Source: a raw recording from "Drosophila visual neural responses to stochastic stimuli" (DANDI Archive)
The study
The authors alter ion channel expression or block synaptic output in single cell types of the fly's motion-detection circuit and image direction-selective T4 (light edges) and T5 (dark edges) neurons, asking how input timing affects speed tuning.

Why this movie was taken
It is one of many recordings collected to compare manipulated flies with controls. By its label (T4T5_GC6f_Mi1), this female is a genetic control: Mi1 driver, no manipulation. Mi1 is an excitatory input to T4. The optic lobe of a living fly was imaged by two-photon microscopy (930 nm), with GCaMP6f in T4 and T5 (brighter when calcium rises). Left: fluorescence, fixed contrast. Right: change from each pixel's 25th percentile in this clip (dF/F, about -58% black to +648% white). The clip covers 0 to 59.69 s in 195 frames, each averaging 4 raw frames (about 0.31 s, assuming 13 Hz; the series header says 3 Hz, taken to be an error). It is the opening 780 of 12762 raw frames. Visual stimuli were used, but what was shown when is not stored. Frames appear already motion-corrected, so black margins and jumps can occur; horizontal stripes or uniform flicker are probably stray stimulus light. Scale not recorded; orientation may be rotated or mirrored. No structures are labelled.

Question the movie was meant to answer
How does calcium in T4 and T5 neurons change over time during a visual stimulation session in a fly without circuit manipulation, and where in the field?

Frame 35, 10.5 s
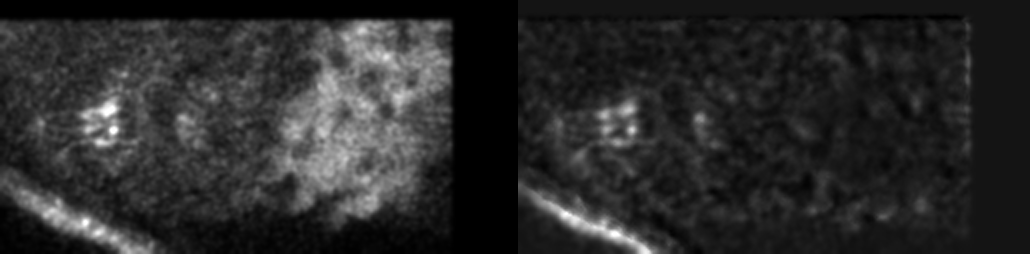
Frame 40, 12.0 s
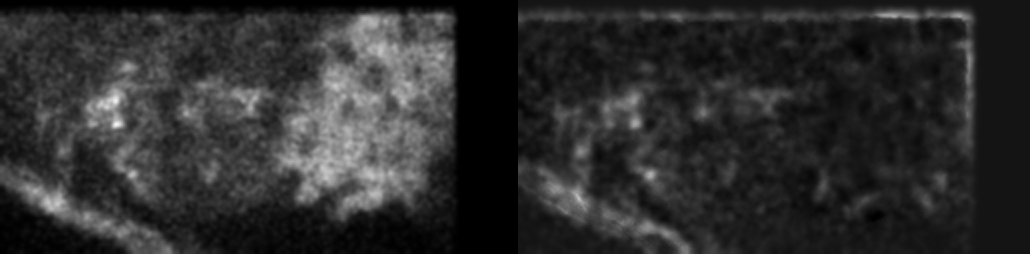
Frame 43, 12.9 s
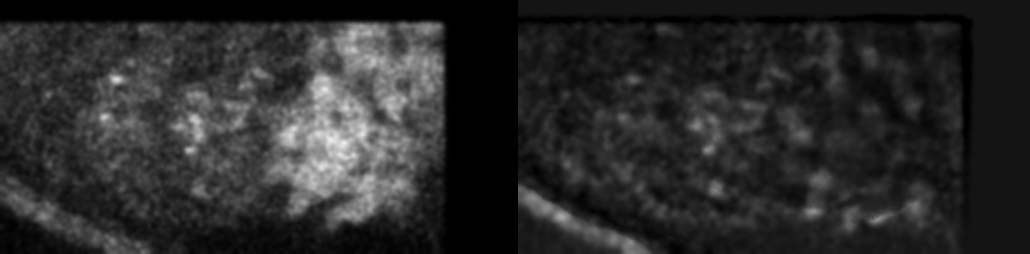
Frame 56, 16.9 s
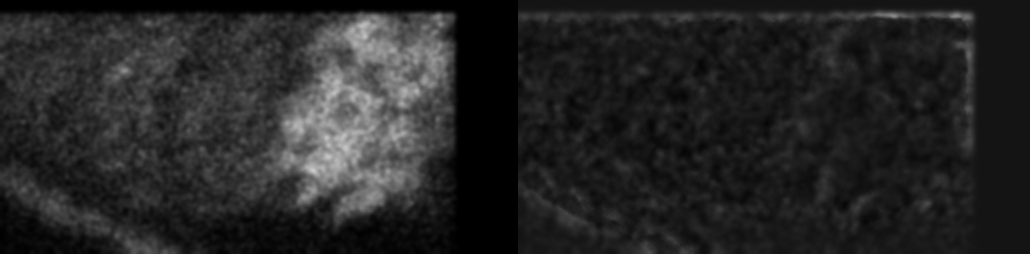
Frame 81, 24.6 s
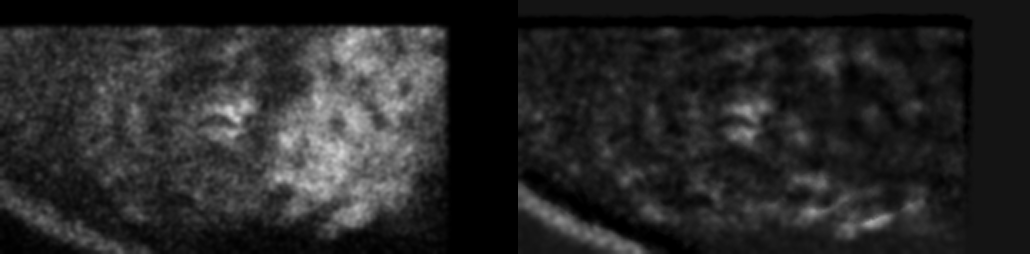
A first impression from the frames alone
Calcium in the probable T4 dendrites seems to travel along the band in each light-edge response. Seen: in all three large responses of the first kind, the end of the band nearest the lower field edge brightens first (10.2, 32.9, 57.5 to 57.8 s). The bright zone then extends toward the other end (11.7 to 12.0, 35.7 to 37.2, 59.7 s) over roughly 2 to 4 s. The notes treat the band as rising as one piece. Known: medulla columns are retinotopic, so a slowly moving edge should excite neighbouring dendrites in order. Inference: the band may record the edge's path across the eye. If so, it would give an internal readout of stimulus position and speed in a recording whose stimulus log is missing. Brain shifts at 32.9 and 57.5 s expose different lengths of band, so the apparent direction needs checking.

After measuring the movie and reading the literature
Activity sweeps along motion-detector dendrites in sequence
In a living fly's brain, the band that probably holds the input branches of light-edge motion detectors lit up from one end to the other in three of three large responses, as a map of the visual field following a moving edge would, although in this fly the cause could not be tested.

Not testable here: the stimulus log, scale and remaining raw frames are missing, so whether the sweep follows an edge, and how fast, cannot be checked directly. The one test that might have separated a moving response from two static ones was inconclusive in this fly.

T4 neurons detect moving light edges. Their dendrites lie in a thin medulla layer that inherits the eye's map through columns such as Mi1 (PMC12488493). An edge crossing the eye should activate that layer in order. The first reader saw this and worried about brain movement.

The order is there in three of three large responses. The end near the lower field edge rises first, and the front takes 1.1-1.9 s per 100 display pixels; event 2 is the least regular. Simulated simultaneous rises, with this movie's shifts, unequal gains and clipping, give at most 0.28 s. Averaging four raw frames blurs time by only 0.31 s. Movement does change the estimated speed: without registration it falls by about half or more in event 3, and in event 1 with one of two strips, but the sign holds. A neighbouring strip shows a rougher version of the same order, so the band is not unique.

In the other flies, all five movies contain an ordered response, but only 7 of 12 responses are ordered. Two of the five reverse direction between responses, the slowpoke fly (-0.34, +0.37) and the Mi4-toxin fly (+0.37, -0.47), with or without registration. In those two a moving waveform beats two static components in 16 of 16 traces. Reversal argues against a fixed delay gradient there. It supports, by inference, a moving stimulus.

The main movie is weaker evidence for that cause. Its order never reverses, its decay is nearly common along the band, and two static components fit almost as well (event 1 residual 0.017-0.040, against 0.014-0.036 moving; event 2 essentially equal). Lobula-plate patches peaking at different times suggest several directions may overlap. Zero of eight segments passed threshold in the putative dark windows, which fits T4. In the Mi4-toxin fly, however, the band responded then too (8 of 8), so band identity and light selectivity remain inferred.

The source paper could not be opened; its abstract does not mention a sweep. The nearest paper read, PMC8769539, already uses timing of edge responses to locate T4/T5 receptive fields in axons. What remains is a view of the same principle in the probable dendrite layer. The observation is real, its likely cause is ordinary retinotopy, and its main use is checking unlabelled recordings.

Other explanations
1. Overlapping sub-stimuli or directions with different, static footprints (main movie): about 25%. For: near-common falls, long responses (1.5-2.8 s against 0.5-1.1 s in most other4/other5 traces), a weak early step in event 2, lobula-plate patches peaking at 8.9-9.2, 10.8 and 12.3 s, and a two-static fit almost as good as the moving fit. Against: graded onset over 6-8 segments in events 1 and 3. In other4 and other5 the two-static fit is worse in 16 of 16 traces.

2. Brain motion, registration error, unequal gain or saturation: about 3%. Null slopes are at most 0.28 in size against 0.92-1.90 measured. Out-of-plane shift is untested. Motion does alter the apparent speed.

3. Intrinsic spread or a fixed latency gradient: about 2%. Contradicted by reversal in other4 and other5; not tested independently in the main movie because its order never reverses.

4. Stray stimulus light: under 1%; it would not show the seconds-long local dendrite and terminal pattern.

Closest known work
Nearest: PMC8769539 (passages read). T4/T5 axon terminals are retinotopically organised, and receptive-field centres are computed from responses to edges in eight directions after correcting a 9.6 degree delay. Same: response time to an edge gives position. Differs: axons in the lobula plate, with known stimuli. What is left as new is only a display of the sequence in the probable dendrite layer, in recordings without a log.

PMC12488493 (passages read): Mi1 columns carry retinotopic coordinates into M10, where they synapse on T4 dendrites. Same: anatomical basis. Differs: EM.

PMC13211874 (passages read): T4/T5 sessions start with ON/OFF edges in four directions at 20 deg/s. Same: the likely kind of stimulus. Differs: another study.

PMC5047565 (passages read): topographic activation of T4/T5 terminals by gratings; no sweep in the passages read.

PMC8371135 (passages read): receptive-field position from bars.

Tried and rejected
The first registration call failed on an unsupported argument and was redone. SVD did not separate moving from static: rank 1 gives 92-96%, rank 2 adds 3-6%. Leave-one-out waveform fits separated them in other4 and other5 but not in the main movie. Earlier whole-line slopes for other2, other3 and other6 include dim or cut ends; the counts use a trimmed line. Some positions in other3 and other5 are fully saturated at peak, so their amplitudes are unreliable. An earlier draft called the repeats "5 of 5" without the 5 of 12 unordered responses, and said only event 3 was motion-sensitive; a check corrected both. The display's 4-frame averaging (0.31 s) limits timing, but cannot make 1-2 s lags. The excerpt (780 of 12762 raw frames) leaves three events, so selection or later reversal cannot be assessed. Only one optical plane was recorded.

